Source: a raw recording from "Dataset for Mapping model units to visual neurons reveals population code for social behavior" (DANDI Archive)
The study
The authors ask how the lobula columnar (LC) visual neuron types, which carry signals from the fruit fly's optic lobe to its central brain, together encode the sight of a female and guide the male's courtship. They silence LC types in courting males, model the behavior with a deep neural network, and image calcium in five types (LC6, LC11, LC12, LC15, LC17).

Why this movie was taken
It is one recording of the imaging collection, made to measure LC responses to visual stimuli. A head-fixed male Drosophila (4-7 days old) on an air-supported ball faced a screen on its right showing moving spots and an animated female; which stimulus played when is not recorded. The tissue is one optic glomerulus, right hemisphere: massed axon terminals of one LC type, not named. Single-plane two-photon imaging of GCaMP6f (brighter when calcium rises). Left: fluorescence, fixed contrast. Right: smoothed rise above each pixel's 25th percentile in this clip. An excerpt from 0 to 59.7 s, 200 frames about 0.3 s apart, each averaging 15 raw frames. Sideways motion is corrected; depth motion and bleaching are not. Fine speckle is photon noise. Scale not recorded.

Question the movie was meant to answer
Does calcium in these axon terminals change during the visual session, and if so, when and where?

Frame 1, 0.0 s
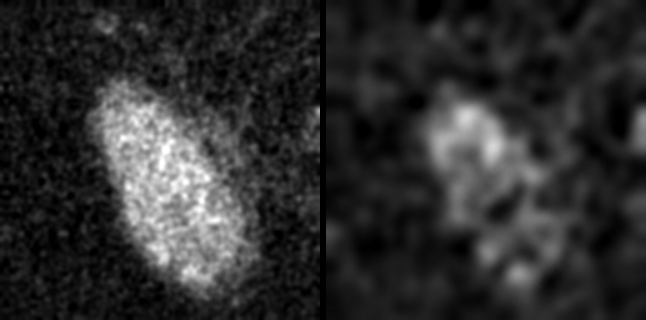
The oval is an optic glomerulus, where the axons of one LC type converge and their terminals synapse onto central-brain neurons. Each LC neuron's dendrites sample a small patch of visual space in the lobula. Other work shows that different types favour different features, such as small moving objects or looming, and that in most glomeruli the axons show no detectable retinal map [PMC5293491], so the whole terminal mass tends to report what was seen more than where. When a preferred feature drives these cells, depolarization opens voltage-gated calcium channels in the terminals. The calcium triggers transmitter release and brightens GCaMP6f. The session asks whether spots or an animated female recruit this type.

At the start, the terminals fill a compact, sharply bounded neuropil with dim surroundings, which fits densely packed axons expressing GCaMP6f. This resting brightness mixes expression level with baseline calcium, so alone it does not show activity. The rise map shows elevation through the whole glomerulus, about 20% above its low level once the faint lift of the surroundings is taken off, strongest at the narrow end (about 35%) and weaker elsewhere (14–25%). Many axons may therefore hold raised calcium as the clip opens, from spontaneous or visual drive. A small depth shift could contribute. Fast bleaching of fresh indicator is unlikely, because the recording had already run for about half an hour.

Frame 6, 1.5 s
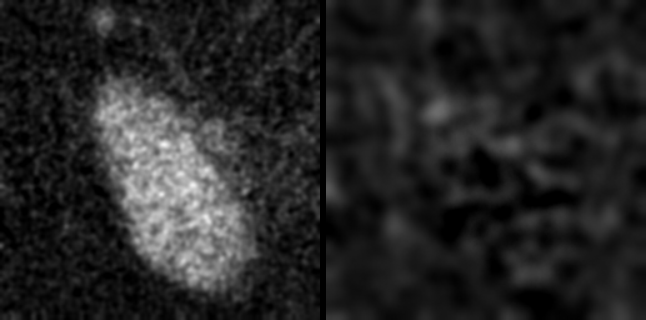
The terminals are settling to their low calcium level for this clip. The elevation present at the start halves within the first 0.3 s, from about 20% to 10%, lingers patchily at the narrow end where it was strongest, and by 1.5 s is only about 3% above the surroundings-corrected floor, while the glomerulus keeps its outline. This could be the tail of a response that began before the clip: once input stops, calcium channels close, pumps and buffers clear calcium from the terminals, and GCaMP6f dims over a few tenths of a second.

A small depth shift could give a similar fall. Fast early bleaching is unlikely in a recording that had already run for about half an hour. The thin strip of apparent rise along one flank at 0.9 s looks more like edge movement than activity, and the small patches that change from frame to frame are within noise. No new response starts here, so this interval mainly provides a quiet baseline for judging later visual drive.

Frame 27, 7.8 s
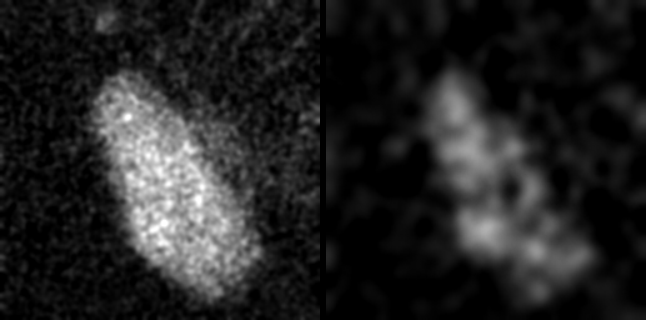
The terminals stay quiet for about six seconds, then calcium appears to rise across the whole glomerulus in a single step. Their signal sinks a little further between 3.6 and 4.5 s, but much of that sink is shared by the surroundings, so it is largely a change in stray light or detector level, with only a few per cent belonging to the terminals. They then stay flat through 7.5 s. By 7.8 s they are about 24% brighter from one end of the neuropil to the other, while the surroundings stay dark. The rise took at most 0.3 s, which fits many LC axons being depolarized together, opening calcium channels and probably releasing more transmitter onto their central-brain partners.

The response is uneven, somewhat stronger at the narrow end and weaker in the middle. With the retinal map largely lost in most glomeruli, these patches need not mark positions in the fly's view; they may reflect differing drive among axons, or noise. A preferred visual feature is a likely trigger, but spontaneous or movement-related input is possible. No neighbouring process comes into view with the rise, so a depth shift is not needed to explain it.

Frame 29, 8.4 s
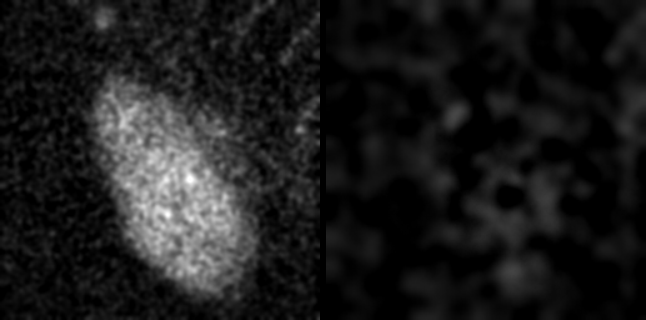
The terminals return almost to their low calcium level within 0.6 s, so the rise at 7.8 s was brief. Just over half of it is lost in the first 0.3 s, leaving faint patches at 8.1 s, and by 8.4 s little stands above the surroundings (about 24%, then 11%, then 5%). The signal drops along the whole glomerulus with no clear travelling front, as expected if a drive shared by many axons stopped: calcium channels close, pumps and buffers clear calcium, and GCaMP6f dims, probably as transmitter release subsides. The roughly halving steps fit this indicator, whose presynaptic signal decays with a time constant near 0.28 s in cultured neurons [PMC6477507].

Faint thin streaks, perhaps neighbouring processes, lie outside the glomerulus at 8.1 and 8.4 s, but they stay near their usual faintness as the terminals dim, and the glomerulus keeps its outline. A brief calcium transient therefore explains this episode better than a tissue movement, although a small depth change cannot be ruled out and the trigger is unknown.

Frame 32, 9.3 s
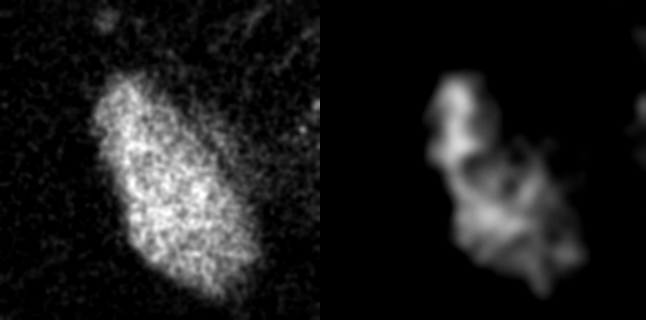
The terminals brighten again, and this time the rise builds over three consecutive frames instead of flashing once. GCaMP6f signal is up along much of the glomerulus by 8.7 s, strengthens at the narrow end by 9.0 s and is strongest at 9.3 s (about 20, 26 and 32% above the low level), while one flank beside that end stays weak. A climb over 0.9 s fits sustained or repeated drive to many LC axons, with calcium entering faster than pumps clear it and probably raising transmitter output. The surroundings darken during the climb, so stray light cannot be its source.

The tissue also moves, or a neighbour becomes active: a thin curved process and a bright spot outside the glomerulus appear abruptly at 8.7 s, then largely fade by 9.3 s. A neurite slipping through the imaged plane is the simplest reading. Because the terminals keep brightening as those structures fade, one brief shift does not easily explain the whole rise, so a calcium response is likely. A lasting change in depth remains possible, and the trigger, visual or movement-related, is unknown.

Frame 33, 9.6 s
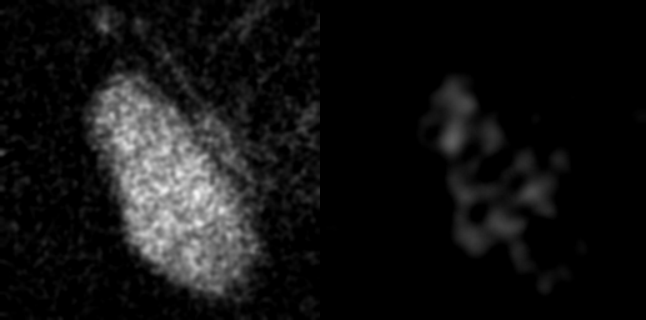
The terminals lose about two thirds of their elevated signal within 0.3 s, so the climb that took 0.9 s ends abruptly. The fall spans the whole glomerulus, including the narrow end that was brightest. On the rise map it looks almost complete, but the surroundings have darkened too; measured against them, the terminals fall from about 32% to 12% above their low level, and the narrow end still holds over 20%. The drive shared by many axons has probably stopped or weakened: channels close, pumps and buffers clear the terminals, and transmitter release subsides. A fall to about a third in 0.3 s is what presynaptic GCaMP6f shows after brief firing in cultured neurons, where it decays with a time constant near 0.28 s [PMC6477507].

A faint thin process shows alongside the narrow end at this moment, so the imaged plane may have shifted slightly. It is far fainter than the process at 8.7 s, and the glomerulus largely keeps its outline, so the fall does not require movement. The field-wide darkening is not neural; it may come from stray screen light or the detector.

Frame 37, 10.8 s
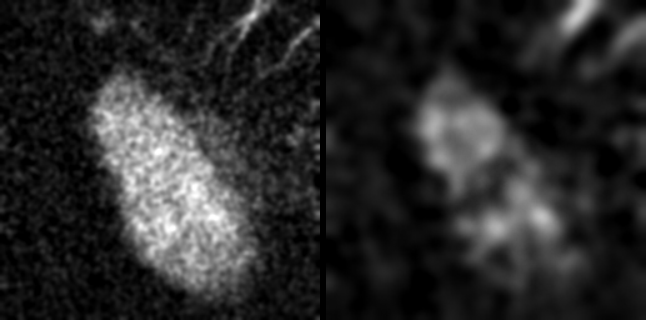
The terminals fall further, to about 5% above their low level by 9.9 s, then brighten again, most steeply between 10.5 and 10.8 s. The surroundings are darkest at 9.9 s and recover by 10.5 s, so part of the apparent return over this time is a field-wide change, perhaps stray light from the screen. Measured against the surroundings, the terminals still climb, through about 8 and 13% to 22%. By 10.8 s GCaMP6f signal stands clearly above background in the narrow end and in patches of the broader half. Many LC axons may be receiving renewed drive, opening calcium channels and probably raising transmitter release.

Outside the glomerulus, branched processes turn bright within 0.3 s at 10.5 s, before the terminals' main rise, where only faint traces lay before. They could be neurites filling with calcium, but neurites or autofluorescent tracheae moving into focus are simpler. They are already fading at 10.8 s while the terminals gain most, so one depth shift does not explain both. A calcium response on top of movement is plausible, but not secure.

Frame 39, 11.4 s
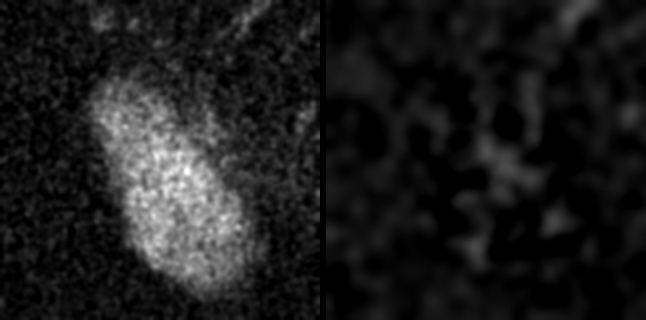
The terminals fall back to their low calcium level within 0.6 s, ending a third brief episode. About half of the signal goes in the first 0.3 s (22% to 11%), and by 11.4 s only weak patches remain, with the narrow end losing the most. If this was calcium, shared drive to the axons has ceased and pumps and buffers are clearing the terminals, so transmitter release probably subsides too.

The branched processes outside the glomerulus fade over the same time, though their fading began at 10.5–10.8 s, while the terminals were still rising. A return of the tissue to its earlier depth could dim both here, but the offset in timing leaves calcium clearance the more economical reading for the terminals.

The three peaks, at 7.8, 9.3 and 10.8 s, are about 1.5 s apart. A repeating visual stimulus or a rhythmic body movement could set such timing, though three events are too few to decide.

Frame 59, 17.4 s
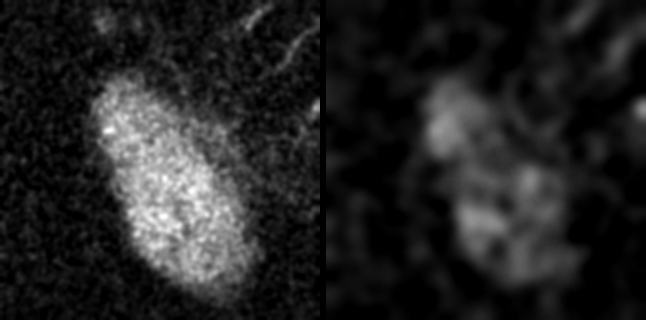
The terminals stay near their low calcium level for about four seconds, then go through two episodes. At 15.6 s GCaMP6f signal jumps within 0.3 s to about 16% above that level, along the whole glomerulus, and decays by 16.5 s. It then climbs again between 16.5 and 17.4 s, to about 20%. The faint elevation at 14.4 s extends into the surroundings, so it is not a glomerular response. The nearly five-second gap after 10.8 s breaks the earlier 1.5 s spacing, so those three peaks look more like a bout than a continuous rhythm.

At both peaks the signal is strongest at the narrow end. Shared drive to many LC axons could open calcium channels and raise transmitter release, perhaps triggered by a visual feature.

No neighbouring process brightens with the jump at 15.6 s, and its fall over several frames fits calcium clearance, so movement is not needed to explain it. At 17.4 s, however, curved processes and a bright spot outside the glomerulus emerge, much as at 10.8 s. Tissue movement accompanies that second rise, possibly when the fly moves; calcium entry during such movement remains possible.

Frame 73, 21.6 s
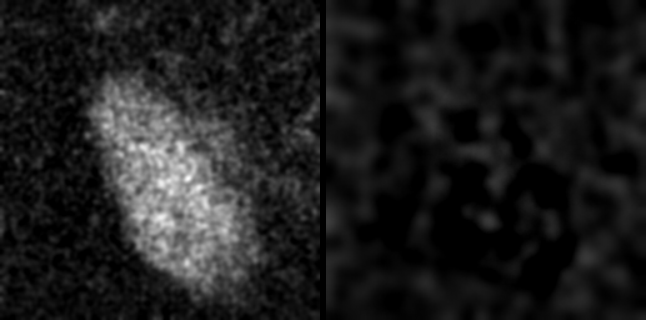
The terminals fall partway from the peak at 17.4 s, hold a plateau, and then peak more strongly before settling. By 17.7 s about half of the rise is gone, but from 18.0 to 18.9 s GCaMP6f signal stays 12–13% above its low level across the glomerulus. At 19.2 s it doubles within 0.3 s to about 27%, greatest at the narrow end, and holds there at 19.5 s. It then decays to about 13% at 19.8 s and 6% at 20.1 s. Many LC axons probably kept some drive through the plateau and then received a stronger shared burst, with a pulse of transmitter release, before pumps and buffers cleared the calcium.

A process outside the glomerulus brightens strongly at 18.9 s, one frame before the terminals, and both are brightest at 19.2 s. Movement through the imaged plane therefore accompanies this burst closely and may add to it. By 19.5 s the process has dimmed by nearly half while the terminals hold their level, so the two do not simply scale together and real calcium entry remains likely.

The small central patch at 21.0 s does not last, and by 21.6 s the glomerulus is at its low level.

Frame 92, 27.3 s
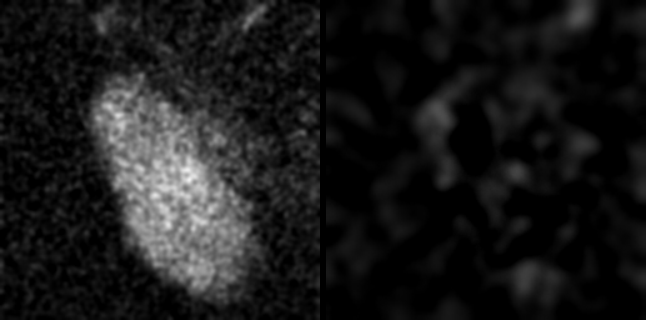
The terminals brighten once more and then subside slowly to their lowest calcium level. GCaMP6f signal is about 10% up by 21.9 s, reaches about 15% at 22.5 s, and drains over the next 1.5 s. The rise covers the narrow end and middle about equally and is weaker at the broad end. Shared but modest drive to many LC axons, with some transmitter release, would fit, and the slow decline suggests that the drive faded instead of stopping at once.

A curved process outside the glomerulus appears with this rise at 21.9 s, so movement accompanies it again. The process is brightest at 22.5–22.8 s and is still in view at 23.4 s, when the terminals have lost about half of their signal. Both fade together after that, so this episode does not separate calcium entry from a depth shift well.

From 25 to 27 s the terminals sit at their floor. By 27.3 s the process faintly returns with only weak patches in the terminals, so a small shift alone produces no glomerulus-wide rise.

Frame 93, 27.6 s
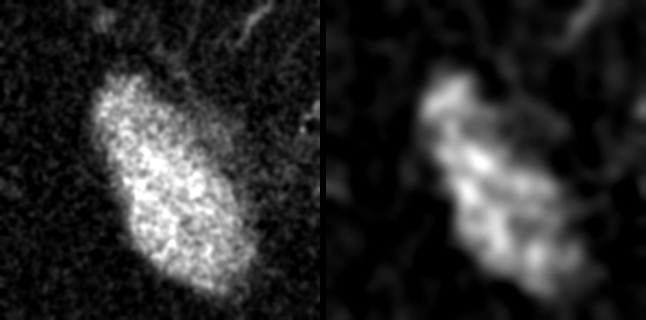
The terminals switch from near their lowest calcium level to a strong elevation within 0.3 s, across the whole glomerulus, averaging about 38% above that level, the largest rise so far. Every part from the narrow to the broad end gains 35–46%, with the narrow tip gaining proportionally most. Many LC axons were probably depolarized almost together, opening calcium channels and raising transmitter release. This indicator can easily rise that fast, and at this sampling no spread from one end to the other can be resolved.

The curved process outside the glomerulus was already in view at 27.3 s and is now only somewhat clearer, so the far larger gain in the terminals is hard to blame on depth alone. That favours real calcium entry. Movement is not excluded, though: a small bright-rimmed structure appears off to one side.

The flank beside the narrow end again stays weak, as at 9.3 s. Axons there may be less driven, or that margin may be slipping out of the imaged plane. Vision or the fly's own movement could be the trigger.

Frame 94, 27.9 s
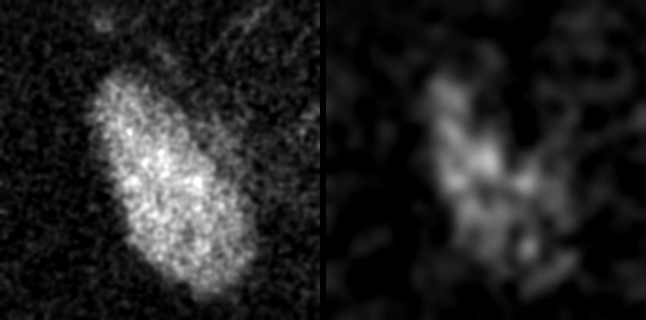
The terminals lose almost half of their elevated signal within 0.3 s but do not return to baseline, so this episode peaks near 27.6 s and is already subsiding. Shared drive to the LC axons has probably weakened: fewer calcium channels open, pumps and buffers clear calcium, and transmitter release likely falls. A drop from about 38% to 21% in 0.3 s fits GCaMP6f decay after a short burst, and resembles the halving that followed the peaks at 7.8, 10.8 and 19.5 s.

GCaMP6f signal remains highest in the middle of the glomerulus, where it was among the strongest at the peak, while the broader end and the narrow end dim more. Axons in the middle may have taken in more calcium or still be receiving input. The flank beside the narrow end stays weak.

The tissue moves too: the curved process outside becomes fainter and thinner, and the bright-rimmed structure fades. A depth shift could therefore account for part of the fall and its patchiness.

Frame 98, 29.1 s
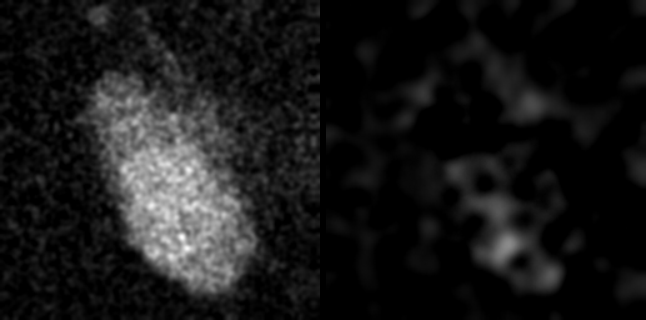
The terminals finish falling by 28.2 s, then go through a second brief episode: GCaMP6f signal edges up at 28.5 s, jumps along most of the glomerulus to about 21% by 28.8 s and is largely gone by 29.1 s. The process outside the glomerulus is faintly visible at both 28.5 and 28.8 s, so the sharp gain between them is hard to blame on depth alone. Many LC axons probably received another short shared drive, admitting calcium and raising transmitter release. This peak follows the last by about 1.2 s, but gaps between peaks so far have ranged up to about 5 s, so the episodes cluster without keeping a fixed rhythm.

The fall looks different. The narrow end drops to baseline or below while patches persist in the broader half, and a different thin process appears beside the narrow end as the previous one vanishes. The narrow end has probably slipped partly out of the imaged plane, so its loss cannot be read simply as calcium clearance; pumps and buffers may still be clearing the rest.

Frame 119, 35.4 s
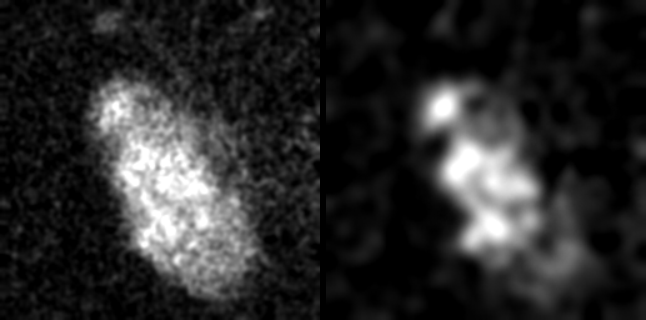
The terminals fall quiet, show two modest rises interrupted by a tissue shift, then produce a strong calcium response. Little signal remains from 29.4 to 31.2 s. A rise of about 10% at 32.1–32.4 s, mainly in the narrow and middle parts, comes as a process outside grows clearer. A second, of about 15%, moves from the narrow end at 33.0 s to the broader half at 33.3 s. By 33.6 s it has vanished: the narrow end falls about 20% below its floor while a thin process appears beside it, so that end has slipped out of the imaged plane and these rises stay ambiguous.

The plane recovers by about 35.1 s. GCaMP6f signal, already about 14% up, then jumps to 36% at 35.4 s, in the narrow end, along one flank and through the middle, with the far broad end rising about half as much. No neighbouring process brightens to match, and the middle, which barely dimmed during the shift, gains as much as the narrow end. This is the clearest evidence yet of calcium entry, probably with transmitter release. The patches suggest that some axons or branches are driven harder than others, though the trigger remains unknown.

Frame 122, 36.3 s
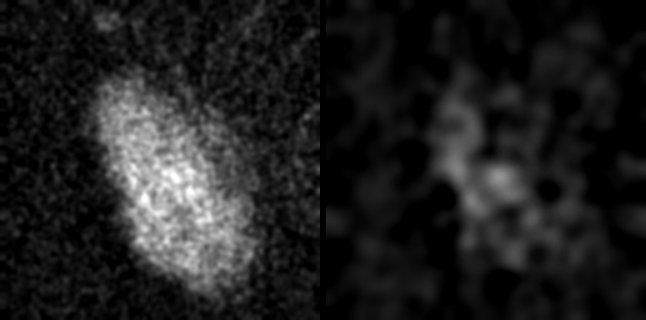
The terminals hold most of their calcium elevation for another 0.3 s, then lose it over the next 0.6 s. At 35.7 s the narrow end has begun to dim while the strip along one flank stays bright. At 36.0 s about two thirds of the peak signal remains, though the most intense patches have faded, and by 36.3 s about one third is left, mainly in the middle and along that flank (36, 33, 24 and 12% above the low level). Drive to these LC axons probably eased around 35.7 s, letting pumps and buffers clear calcium as transmitter release subsided. This decay is slower to begin than those after 7.8 or 27.6 s, which suggests that drive lasted longer.

The main active patches recur at 35.4 and 35.7 s in roughly the same places, so they are not photon noise and support uneven drive among axons or branches. A faint thin process appears beside the narrow end at 36.0 s, so some depth shift accompanies the fall, but the glomerulus largely keeps its outline, so calcium clearance remains the better explanation.

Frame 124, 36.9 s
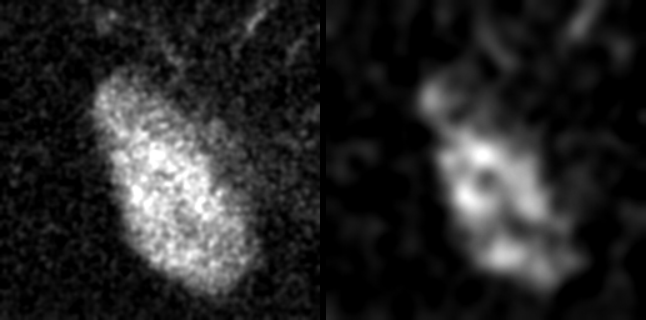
The terminals are driven again before they have fully settled, and calcium climbs in two steps. By 36.6 s GCaMP6f signal is up to about 20% from the narrow end into the broad half. By 36.9 s it jumps to about 32% through the middle, both flanks there and much of the broad half, while the narrow end lags, its tip no higher than at 36.6 s. Many LC axons have probably received another shared depolarization, reopening calcium channels and raising transmitter release.

A process outside the glomerulus sharpens at 36.6 s, while the terminals are only part-way up, and is no brighter at 36.9 s. Movement therefore accompanies the onset, but depth alone poorly explains the larger second step.

The narrow end was strongly active at 35.4 s, so the pattern has changed: different axons may be recruited, or that end may have partly left the plane. The gap of about 1.5 s since 35.4 s is one of several short gaps, but others have been much longer, so renewed drive within a bout is a safer reading than a regular rhythm.

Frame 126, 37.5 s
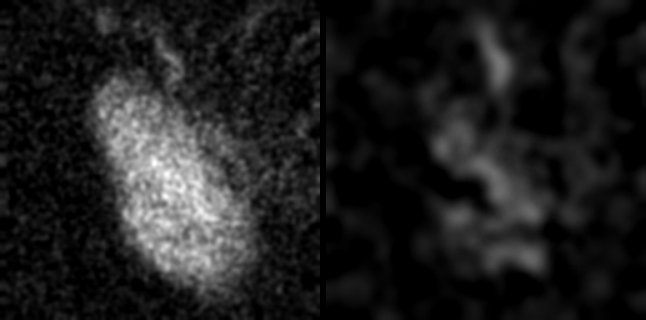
The terminals hold much of their calcium elevation until 37.2 s, then lose most of it by 37.5 s. The decline is uneven at first: one flank and the broad half weaken by 37.2 s, while a spot where the narrow end meets the middle stays intensely bright in nearly the same place as at 36.9 s. That persistence makes photon noise unlikely and suggests that a local cluster of axon branches is still being driven or took in more calcium. Drive then probably eases, calcium channels close, pumps and buffers clear the terminals, and transmitter release subsides, leaving weak patches in the middle and broad end.

The tissue moves as well: one process outside the glomerulus fades as another sharpens beside the narrow end at 37.2 s, so the early change in pattern may partly reflect depth. This second process remains in view at 37.5 s, though altered in shape, while the terminals dim sharply. Calcium clearance therefore probably dominates the final fall, although the softer glomerulus edge leaves some depth shift possible.

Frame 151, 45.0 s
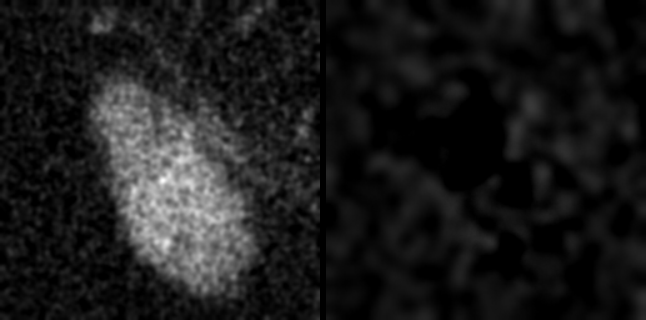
The terminals rebound once more, clear, and then stay mostly quiet apart from one sharp episode. At 37.8 s GCaMP6f signal climbs back to about 19% above its low level, 0.9 s after the peak at 36.9 s, strongest from the narrow end into the middle. It then drains to about 4% by 38.7 s. Drive to many LC axons probably resumed briefly before it stopped, and transmitter release fell toward its resting rate. The process beside the narrow end fades over the same second, so the plane shifted somewhat as the signal fell.

At 40.8 s the signal jumps within 0.3 s from about 2% to 18%, along the whole glomerulus. It drops to about 10% by 41.1 s, lingers at 41.4 s where the narrow end meets the middle and in part of the broad half, and is gone by 42.6 s. No process outside the glomerulus sharpens with it and the surroundings stay level, so this is good evidence for a short shared calcium entry followed by clearance.

From 42.6 to 45.0 s the terminals sit at their floor. At 45.0 s a seam shows beside the narrow end, so a slight depth change may add to its low signal there.

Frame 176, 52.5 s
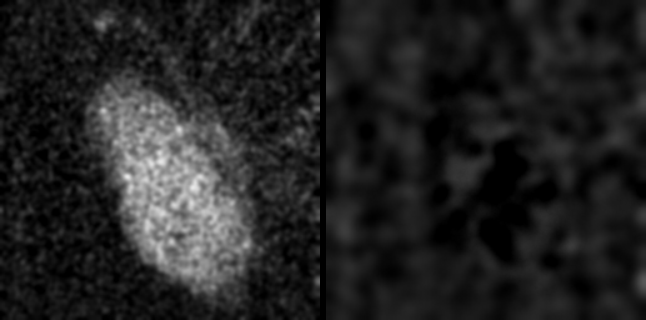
The terminals remain close to their low calcium level for most of this stretch, so drive to this LC type is weak, with one brief exception. GCaMP6f signal rises from about 2% at 48.6 s to 8% at 48.9 s and 14% at 49.2 s, strongest at the narrow end with weaker spread into the broad half, and is lost by 49.8 s. Patches at 50.1–50.4 s reach only about 5%. Slight, short-lived calcium entry into many axons is plausible at 49.2 s, probably with a small pulse of transmitter release.

The tissue moves independently of this rise. A process outside the glomerulus sharpens at 48.0–48.3 s while the terminals stay within 3% of their floor, and it has gone when they brighten at 49.2 s. Movement that brings this process into view therefore need not brighten the terminals, which supports real calcium change in their stronger episodes.

The surroundings are raised around 45.5, 48 and 51.6–52.5 s, so the faint lift of the glomerulus at those times is more likely stray light or a detector change than a response. An absent or ineffective visual stimulus, or adaptation to it, would fit the weak activity.

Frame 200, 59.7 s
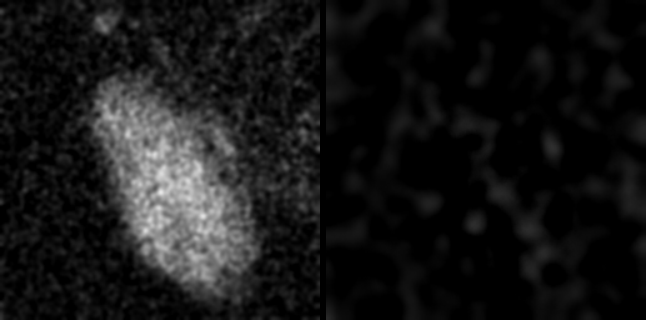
The terminals leave their long, mostly quiet stretch for two main calcium episodes, then end the clip near their floor. A small rise of about 9% at 53.1 s comes first. GCaMP6f signal then climbs from 54.0 s to about 20% at 54.6 s, strongest in the narrow end, and drains to about 5% by 55.5 s. A second, more ragged elevation of 10–15% runs from 56.7 to 58.2 s, peaking at 57.3 s, again led by the narrow end with separate patches in the broad half. Many LC axons probably received shared drive each time, admitting calcium and raising transmitter release.

A bright spot beside the glomerulus appears at 54.3 s with the first rise, much as at 8.7 s, so some tissue movement accompanies it. The spot is still bright at 55.2–55.5 s, when the terminals have dimmed to a quarter of their peak, so it does not mark a depth that by itself makes them bright. At 57.3 s the spot is weak and no process stands out, so calcium entry is the simpler reading there.

Patches linger at 58.5 s and are nearly gone by 59.4 s, consistent with calcium clearance. Calcium in these terminals thus probably rises in brief, uneven, largely glomerulus-wide bouts, but without stimulus timing the movie cannot show that vision triggers them.

